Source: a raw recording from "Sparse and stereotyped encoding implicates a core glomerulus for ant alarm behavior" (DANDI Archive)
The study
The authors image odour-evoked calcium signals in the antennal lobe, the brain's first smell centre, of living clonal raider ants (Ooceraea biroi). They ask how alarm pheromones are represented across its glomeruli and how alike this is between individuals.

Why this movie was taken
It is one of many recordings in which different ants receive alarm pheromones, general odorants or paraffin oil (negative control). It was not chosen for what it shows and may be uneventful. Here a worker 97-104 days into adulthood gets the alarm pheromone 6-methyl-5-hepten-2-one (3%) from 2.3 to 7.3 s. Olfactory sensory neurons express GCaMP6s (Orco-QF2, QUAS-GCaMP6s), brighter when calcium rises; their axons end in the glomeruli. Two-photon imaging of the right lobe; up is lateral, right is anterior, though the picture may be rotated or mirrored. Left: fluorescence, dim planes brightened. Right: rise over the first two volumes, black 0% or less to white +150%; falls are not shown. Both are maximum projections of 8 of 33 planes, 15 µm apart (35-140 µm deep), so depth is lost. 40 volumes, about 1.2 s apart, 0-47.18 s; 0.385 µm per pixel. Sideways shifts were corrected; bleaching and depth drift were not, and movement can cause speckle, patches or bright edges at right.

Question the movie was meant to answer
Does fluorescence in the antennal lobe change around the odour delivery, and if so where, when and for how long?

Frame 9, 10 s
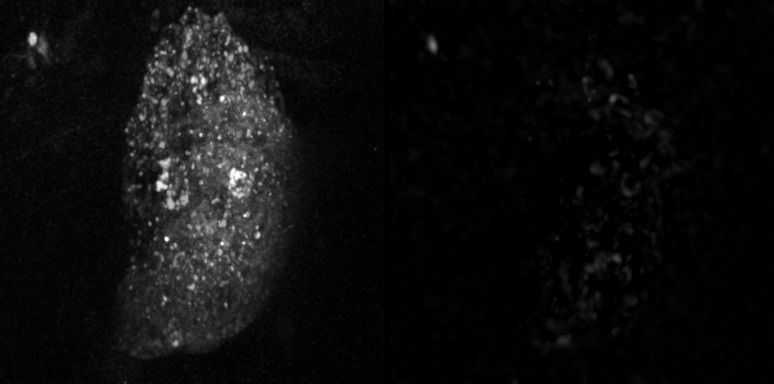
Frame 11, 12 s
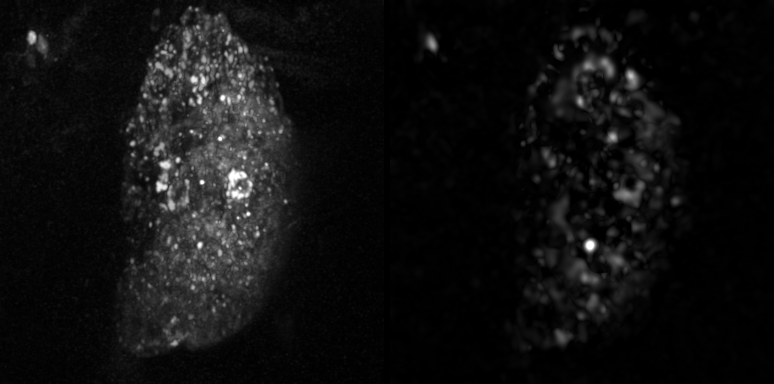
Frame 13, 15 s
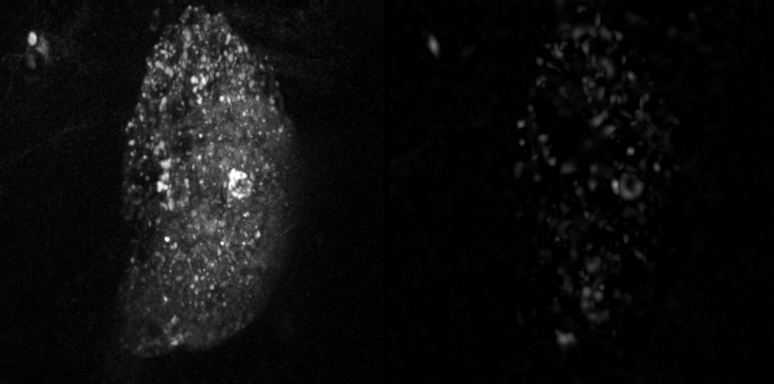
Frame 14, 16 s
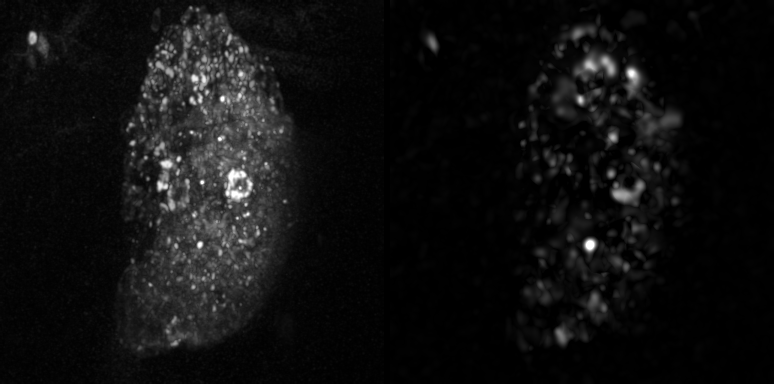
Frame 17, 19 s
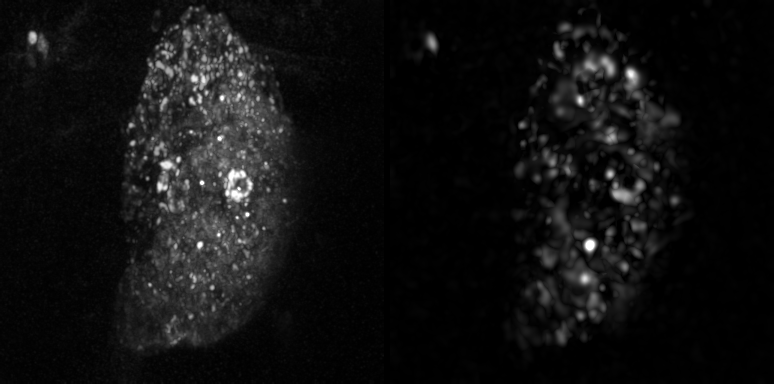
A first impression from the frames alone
One probable glomerulus keeps raised terminal calcium for at least 35 s after a 5 s alarm-pheromone pulse. The frames show the clump's medial rim brightening at 8 s, a faint ring at 10 s while the lobe was quiet, and a strong crescent by 12 s that plateaus at about 16-22 s. A ring is still visible in near-baseline volumes at 33, 38, 41, 44 and 46 s. The displacement-linked lateral patches come and go, but this signal does not vanish after 11 s. From established knowledge, GCaMP6s usually decays over a few seconds at most, so indicator kinetics alone would not hold the signal this long. By inference, the odour lingers on the antenna, these neurons fire persistently, or their terminals clear calcium slowly. A lasting alarm signal in one channel could keep the ant alert after the plume has gone. A slow residual depth drift through a bright structure remains the main rival.

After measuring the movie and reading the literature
Alarm-odour signal in one glomerulus outlasts the pulse
After a five-second puff of an alarm pheromone, the nerve endings in one smell unit of a living ant's brain brightened over several seconds and were still bright about 40 seconds later when the recording ended, and tissue movement alone does not explain it.

What could not be tested comes first: no paraffin-oil trial, red channel, full-depth registration or odour trace was available.

In this ant's antennal lobe, one ring-shaped cluster of sensory endings, probably a glomerulus, brightens after a 5 s pulse of 6-methyl-5-hepten-2-one and stays bright to the end of the clip. Relative to the lobe, the ring is near 1.0 before odour, 1.19 at 8.5 s, 1.43-1.49 at 16-22 s and 1.40-1.52 at 45-47 s, about 40 s after the odour command ended.

Movement contributes. The lobe flips between positions, and the ring's lower rim follows each flip, so the crescent in a single volume cannot be read as calcium, and the start at frames 4-6 is partly displacement. Because the movie is a maximum of 8 of 33 planes, sliding between planes could in principle brighten the ring.

Three tests go against movement as the whole cause. Pairing volumes in similar positions, the ring gains 10-36% from 8 to 42 s while the typical patch loses 1-11%; none of 355 patches exceeds it in 5 of 5 windows. At similar positions in a 4-methyl-3-heptanol trial of the same ant, the ring is 17-36% dimmer than in the main movie, below all of about 305 other patches in 4 of 4 late pairs. A second trial of this odour in the same ant repeats the rise, 9-34%, none of 365 patches above it in 5 of 5 windows.

Two other ants given this odour show a slow rise at one central-anterior spot, matched for position: x1.32-1.34 falling to 1.10 at 45 s in one, x1.37 to 1.29 in the other, where late matching is weaker. I cannot show these are the same glomerulus. In all, 4 of 4 trials in 3 ants.

Against a special alarm channel, two other glomeruli respond to 4-methyl-3-heptanol with long tails, x1.67 at 13 s and 1.27 and 1.13 at 44 s. They do decay, unlike the ring, but odour, dose and clipping differ. The ring also falls during that trial, so it can change without this odour. Lingering odour, continued firing and slow calcium clearance remain untested, as does any role in alertness.

The source paper could not be opened. Its follow-up, PMC11265976, reuses the dataset, sums responses over frames 6-40 and plots time courses, so long tails were probably visible to the authors. Prolonged receptor-axon calcium is known in Drosophila, though most responses end within 20 s (PMC5960692).

Verdict: a real, lasting response, selective between the two odours compared in this ant; a new case of a known kind, cause open.

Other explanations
Depth drift through a bright structure: explains the flicker of the lower rim and part of frames 4-6; not the matched gains (0 of 355 patches above, 5 of 5 windows) nor the opposite ring change at like positions in another trial. Depth matching is imperfect, so about 8% as the whole explanation.

Projection or display artefact: the movie shows 8 of 33 planes as a maximum, so a glomerulus sliding between unsampled planes could brighten or dim. The raw left panel shows the same rise, so dF/F scaling did not make it. Plane sampling is part of the depth rival. Clipping only reduces the rise. About 1% for display alone.

Slow spontaneous or airflow-evoked change: the ring's fall in 1 of 1 trial with another odour shows it can change without this odour. The rise in 2 of 2 same-ant trials of this odour, with similar timing, argues against chance. No paraffin oil. About 6%.

Bleaching: wrong direction.

Privileged alarm channel with neuronal persistence: not excluded; other glomeruli also have long tails. About 12%.

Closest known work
Nearest opened: PMC11265976. Same transgenic line, microscope, olfactometer and sensory terminals; plots alarm-odour time courses and reports that 3-hexanone responses in PGb decline more slowly in old ants. Differs: 48% of other odours; tens-of-seconds persistence is not discussed. Left as new: this odour at 3% and a plateau to 47 s in one ring.

PMC5960692 (opened): Drosophila receptor-neuron axons show on, off and prolonged calcium responses after 10 s odours. Same: terminal calcium outlasting the odour. Differs: in most glomeruli positive responses reached baseline within the 20 s recording; odour pulses were checked by photoionisation and residual odour sucked away.

PMC3499765 (opened; word search gave no match, so nothing is taken from it).

PMC4994068 (not opened; abstract excerpt): high-intensity odour pulses induce sustained sensory-neuron responses in Drosophila.

PMC9941220 (not opened; excerpt): alarm pheromone and behaviour of this ant; no imaging in the excerpt.

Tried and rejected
The first patch-gain script crashed at the image edge and was rerun, then repeated with automatic position matching in all six movies.

A late-frame regression on the first position component predicts ring/lobe 1.39-1.48 for frames 1-6 against observed 0.99-1.11. It agrees with a real rise, but r is only 0.56; not relied on.

Control spots in the main movie at (y 243, x 200) and (y 60, x 205) show no lasting rise relative to surround (about 0.87-1.17).

Ethylpyrazine spot (y 105, x 272): trace rises to x1.35 of surround, but matched gains were ordinary; rejected.

In the second same-odour trial of this ant the ring rises between frames 1 and 2, before odour (95 to 111, r 0.66), a position jump; frames 3-7 serve as its baseline. In the other two ants the lobe also jumps at frame 3, so matched baselines were mostly frames 3-6; in one ant late match quality is low (spot r 0.74-0.79), and 1 of 336 patches exceeds it at 24 s.

